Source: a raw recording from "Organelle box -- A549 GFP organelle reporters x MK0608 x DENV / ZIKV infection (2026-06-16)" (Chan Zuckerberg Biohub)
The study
Live A549 human lung adenocarcinoma cells, each well carrying one GFP organelle marker and one mCherry virus reporter, are filmed with or without dengue or Zika infection, and with MK-0608 (an inhibitor of viral genome replication) or its solvent DMSO. The collection allows organelles and reporter to be compared across these arms.

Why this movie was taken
It is one of 9 fields of well B2, uninfected with 30 µM MK-0608, a drug-only control for the dengue wells. Fields of one well may overlap and are not independent replicates. Top left: GFP-TOMM20 (mitochondrial outer membrane), maximum projection that may miss part of the cells' depth. Top right: label-free phase, one plane. Bottom left: mCherry pAL40, a dengue infection sensor; from general knowledge, such sensors sit in the endoplasmic reticulum and move into the nucleus when cut by viral protease. Bottom right: merge, GFP green, mCherry magenta. Spinning-disk confocal, 0.353 µm per pixel. Only 4 frames, at 0, 6, 12 and 18 h after the first frame; cells can move, divide or detach unseen between them. Contrast is fixed, gamma 0.7; bright parts can saturate. No bleaching, drift or focus correction. Time of drug addition is not stated.

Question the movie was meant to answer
In uninfected cells given MK-0608, do mitochondria, sensor signal and location, or cell number and shape change over 18 h, and if so how?

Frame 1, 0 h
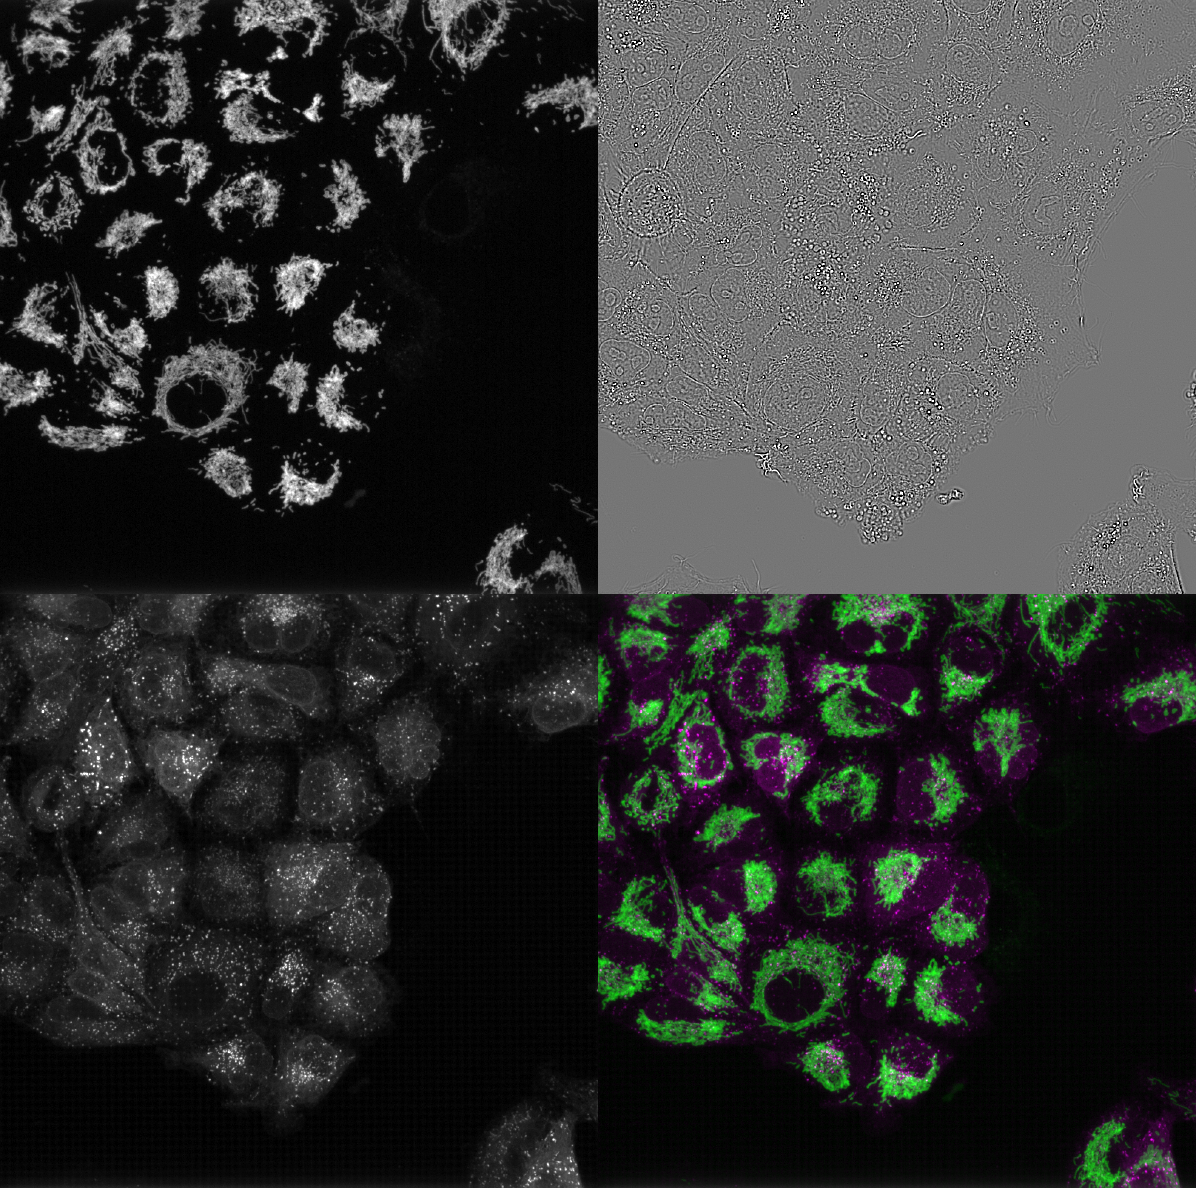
These A549 cells form an epithelial island with free edges and are probing whether MK-0608 alone disturbs a lung-derived cell. The drug is a 2'-C-methyl adenosine analogue that, once phosphorylated, stops viral RNA polymerase. With no virus here, any effect must fall on the host. Mitochondria are a sensible place to look, because related 2'-C-methyl nucleotides are taken up by mitochondrial RNA polymerase and end its transcripts [PMC3499576].

The island is already dividing. Near one side, a cell has rounded into a sphere about 23 µm across in phase, held by thin retraction fibres. A bar through its middle excludes the sensor, and short mitochondria surround that bar, as expected if chromosomes are aligned at metaphase.

The interphase mitochondria look healthy in form: TOMM20 outlines dense tubular networks, packed as caps or rings around nuclei, with short separate pieces toward the periphery. One large cell spreads long filaments around a big nucleus. At least one cell is binucleate. A few flat cells at the right margin, clear in phase, show almost no TOMM20 or sensor, so expression is uneven.

The sensor is mostly cytoplasmic, a haze with bright puncta of varying abundance. Many nuclei carry a thin sensor rim, consistent with an uncut, ER-anchored protein in the nuclear envelope, and none shows the strong filling expected after viral protease cleavage. The puncta are probably lysosomes or aggregates, since mCherry fluorescence persists in lysosomes [PMC3931630].

Because drug timing is unknown, this may not be a pre-drug baseline.

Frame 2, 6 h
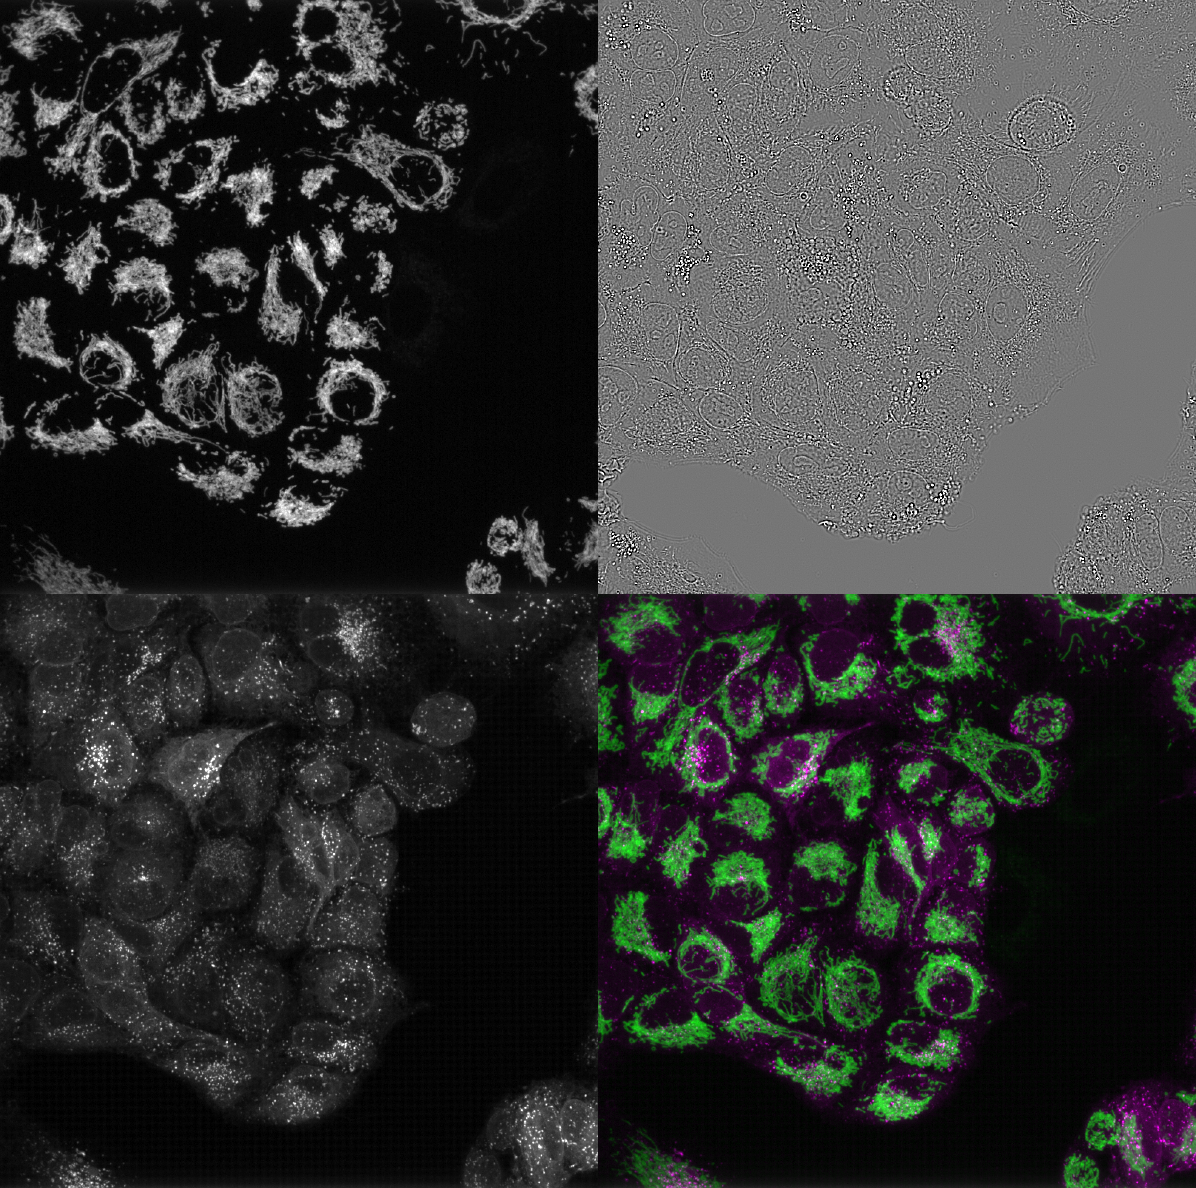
The island keeps growing and rearranging, so these cells can still cycle with MK-0608 present. The rounded cell seen at 0 h is gone and spread cells occupy its place, which fits a completed mitosis. Where the large cell with the big nucleus lay, two neighbouring nuclei now each sit in a basket of long, thin mitochondria; they are probably in its daughters, though the division went unseen. Near the upper right edge, another cell has rounded into a sharp sphere in phase, with short mitochondria scattered through it and the sensor spread across its whole area. This fits mitosis, when CDK1-driven Drp1 fission [PMC8595210] and nuclear envelope breakdown are known to occur; early death is less likely given the smooth outline. A smaller rounded cell nearby, rough in phase with clumped mitochondria, could be newly divided or dying. Pairs of small, compact cells elsewhere may be recent daughters.

In the other cells TOMM20 still marks tubular networks, with no general fragmentation or swelling, although mitochondrial form would not reveal a modest loss of transcription or respiration. In one of two strongly sensor-expressing neighbours, puncta that had ringed the nucleus now gather to one side of it, as late endosomes and lysosomes do when dynein carries them inward; its neighbour's were already clustered. Interphase nuclei still show no strong sensor accumulation.

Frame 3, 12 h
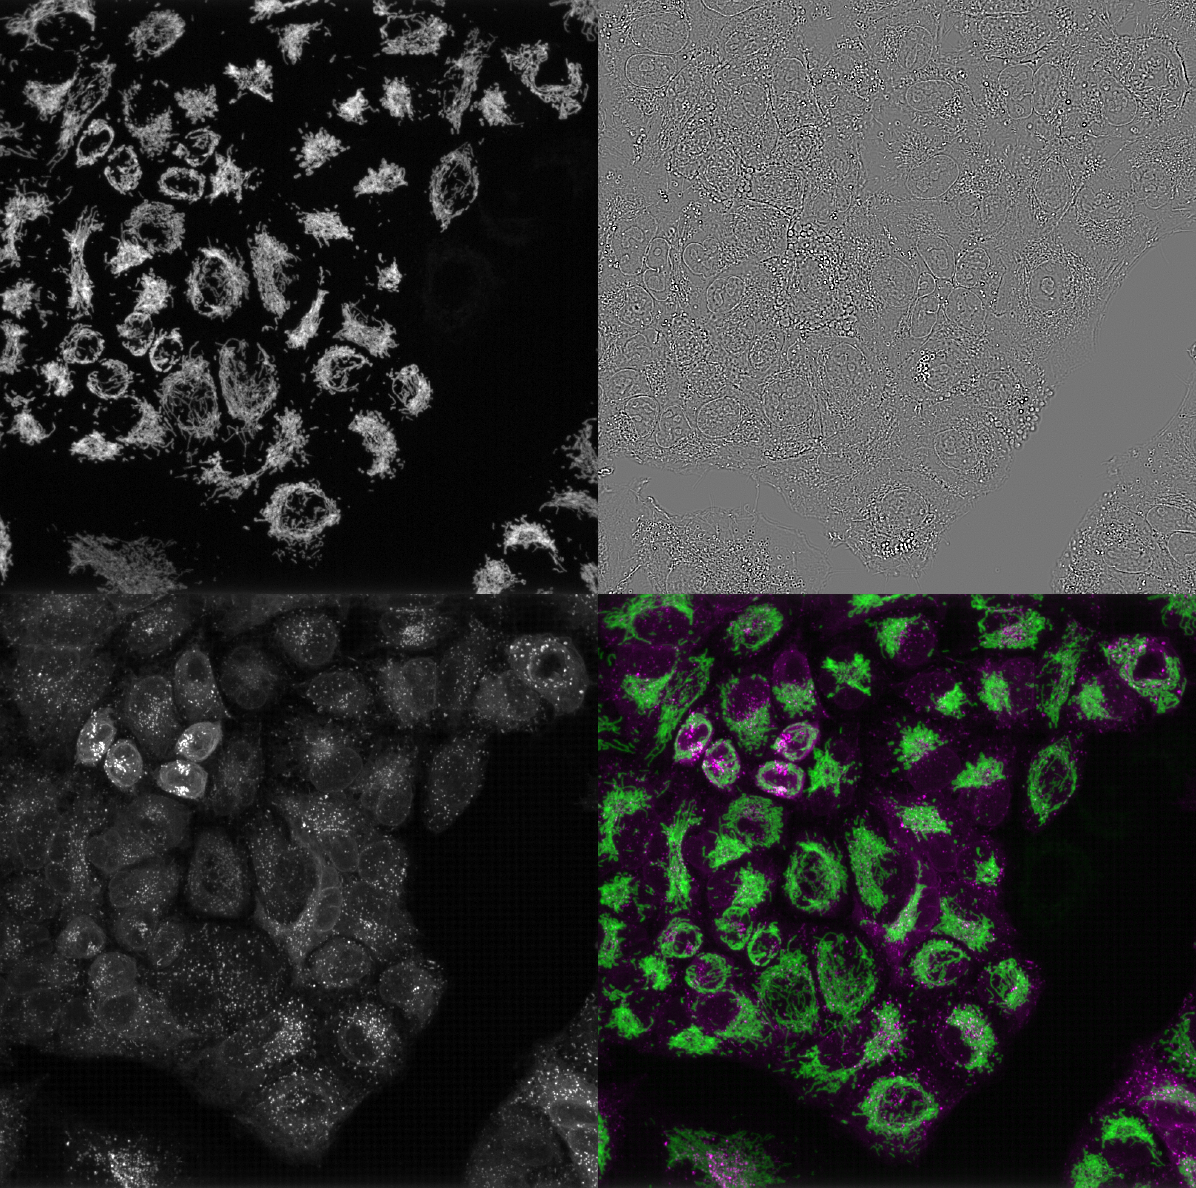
The cells are still dividing under MK-0608. The two strongly sensor-expressing cells noted at 6 h are gone, and in their place sit two pairs of small, compact cells, each with a thin ring of mitochondria around its nucleus. They are most likely sister pairs: all four carry bright sensor puncta, as expected if long-lived lysosomes or aggregates were shared out at division. Each pair holds about as much total sensor as the single cell before it, within roughly a tenth, but in a quarter to a third less area, so they look brighter through packing rather than new sensor activation. Beside the large neighbours, four more small cells show the same thin mitochondrial rings and rounded sensor outlines, and are probably two further recent pairs.

The rounded cell near the upper edge is no longer there, and spread cells occupy that area; this fits completed mitosis, though its daughters cannot be identified. The sheet has also filled more of the upper right, through growth, spreading or migration.

The large neighbours remain side by side with long mitochondria. A faint line in phase runs between them, but the sensor shows no clear boundary, so one binucleate cell is also possible. TOMM20 networks stay tubular elsewhere, and the sensor shows no strong nuclear build-up, so no obvious drug toxicity has appeared.

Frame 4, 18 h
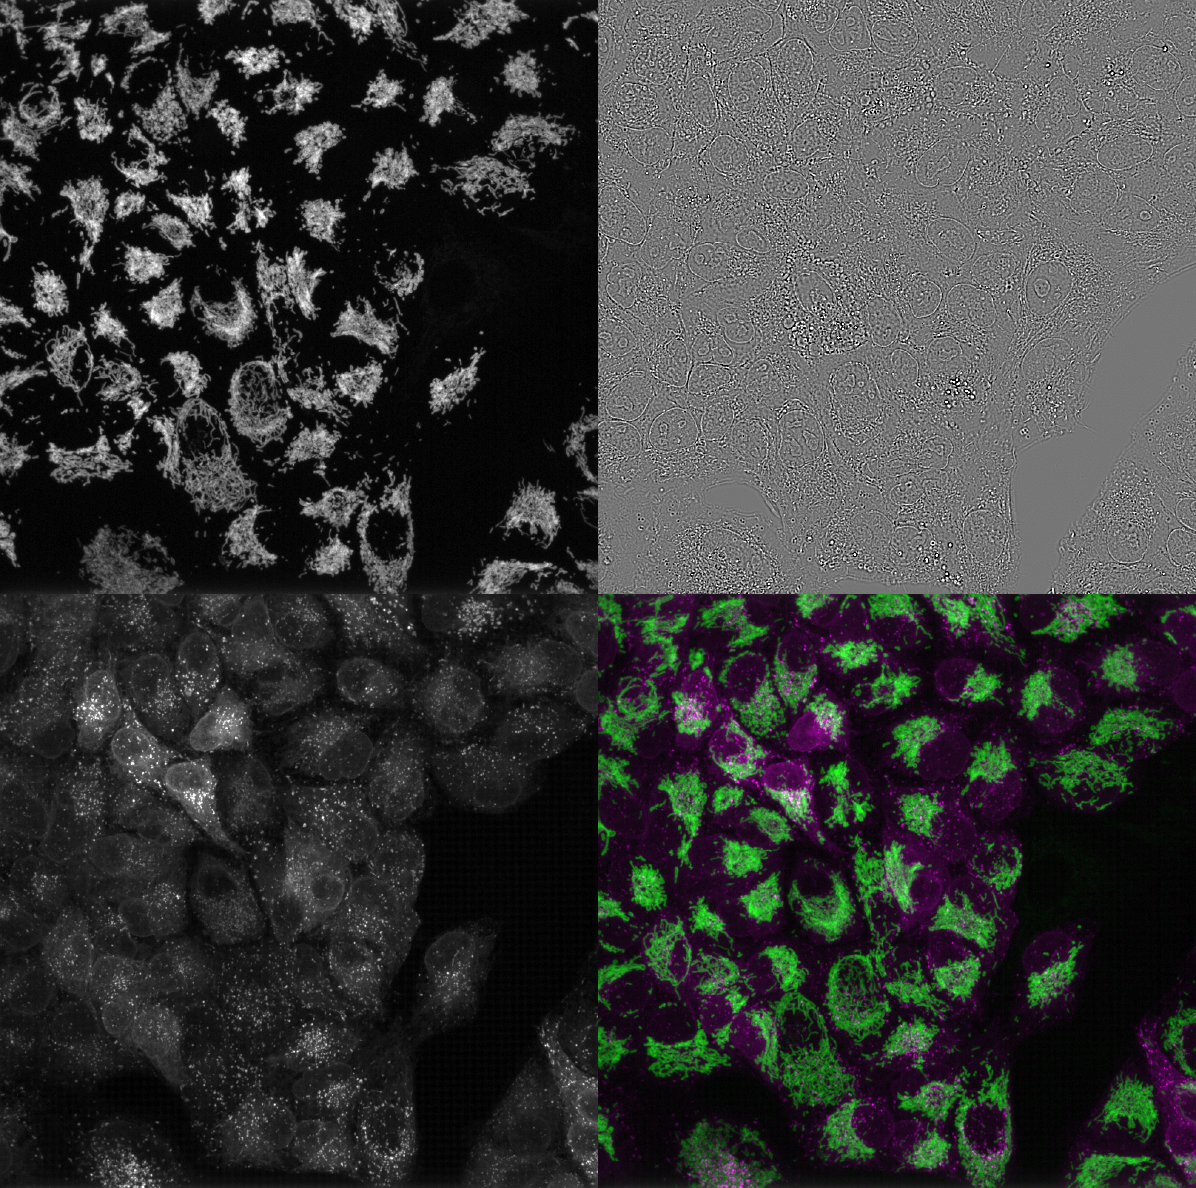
The small, sensor-bright cells are spreading back into the sheet, as daughters usually do in early interphase. Four bright cells still occupy that area, now larger, two of them drawn out into tapered tails. Their thin mitochondrial rings have given way to networks gathered mostly to one side of the nucleus, probably as their microtubules repolarise. Sensor puncta scatter widely through one of the stretched cells but stay massed beside the nucleus, among the mitochondria, in others, as expected if lysosomes gather around the same microtubule centre. In two, the nucleus is about as bright as the cytoplasm or slightly brighter. Without virus this cannot be dengue cleavage; high expression, leakage of small fragments or cell thickness could explain it, so it marks the sensor's background.

The nuclei of the large neighbours have moved apart, from about 20 to 26 µm, and their mitochondria polarise separately. This leans toward two cells over one binucleate cell, but the sensor still shows no boundary between them.

The island extends farther along its lower edge, narrowing the gaps by growth or migration, and is clearly more crowded than at the start. Some mitochondria look shorter and chunkier, but long tubules persist elsewhere, so 18 h gives no clear sign of general mitochondrial damage. From this field alone, a mild slowing of growth would be missed.

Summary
These uninfected A549 cells form an epithelial sheet that grew, divided and rearranged under MK-0608, while keeping mitochondrial networks of the kind healthy cells maintain through fusion, fission and microtubule transport. At 0 h, TOMM20 outlined tubular caps and rings around nuclei, the dengue sensor gave a haze with puncta and thin nuclear rims, and one rounded cell was probably at metaphase. By 6 h that cell had gone, another rounded cell with scattered short mitochondria was probably in mitosis, and two large neighbours lay where one large cell had been. By 12 h, two strongly sensor-expressing cells had been replaced by two compact pairs, probably daughters, with thin mitochondrial rings; four other small cells with similar rings suggest two more divisions. By 18 h, four bright cells there had spread, with mitochondria mostly gathered to one side of the nucleus, as expected when interphase organisation returns. Labelled cells rose, by hand count, from about 40 to over 60, and cells came to cover about 94% of the field instead of 73%. The sensor showed no sheet-wide move into nuclei.

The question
The movie answers this partly. Mitochondria changed with the apparent cell cycle and cell shape, but tubular networks persisted at 0, 6, 12 and 18 h without general fragmentation, swelling or loss of TOMM20. Tubule length dipped by about a tenth at 18 h, still within the range of two uninfected DMSO fields, and TOMM20 brightness stayed within about a tenth of its start. Sensor puncta regrouped in individual cells, but nuclei stayed at about 0.7–0.8 of nearby cytoplasm, against about eightfold brighter nuclei in an infected, DMSO-treated field at 18 h, so there was no population-wide activation. Cell number rose and the gaps narrowed, although cells crossing the field edge contribute; the DMSO fields, starting at similar cover, filled to about 99%, and two more MK-0608 fields to 95–97%. So MK-0608 caused no obvious toxicity here. With few fields, an unknown drug-addition time and no functional readout, slightly slower growth or reduced mitochondrial transcription or respiration cannot be excluded; a close relative, 2'-C-methyladenosine, does impair mitochondrial transcription in cultured cells [PMC3499576].

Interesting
1. The large cell's probable daughters stayed large, with long filamentous mitochondria, at 6–18 h. Large size and network form may be inherited together, perhaps through higher ploidy. No sensor boundary ever separated them, and binucleate cells occur in this sheet, so cytokinesis may have failed. Confidence is moderate for nuclear division and low for ploidy and for complete separation. Minutes-scale tracking with a membrane marker, then DNA-content staining, would test these.

2. Two neighbouring, strongly sensor-expressing cells apparently divided within the same interval, 6–12 h, each pair keeping about its parent's total sensor. They may be sisters with matched cycles, passing on expression and puncta; chance is also possible, since other cells seem to have divided in that interval too. Confidence is moderate for the divisions and low for synchrony. Lineage tracking with a FUCCI reporter would test it, and LysoTracker would show whether the puncta are lysosomal.

3. Dense, phase-visible granules persist near the island's centre at all times, around what appears to be one cell with fine sensor grains, and outline that cell by 12 and 18 h. Its mitochondria stay tubular and it shows no sign of dividing. They could be lipid droplets, lamellar bodies (A549 cells resemble alveolar type II cells), vacuoles or debris on top. Persistence is fairly certain; identity and any drug link are not. BODIPY and LAMP1 or ABCA3 staining, compared with DMSO, would distinguish them.

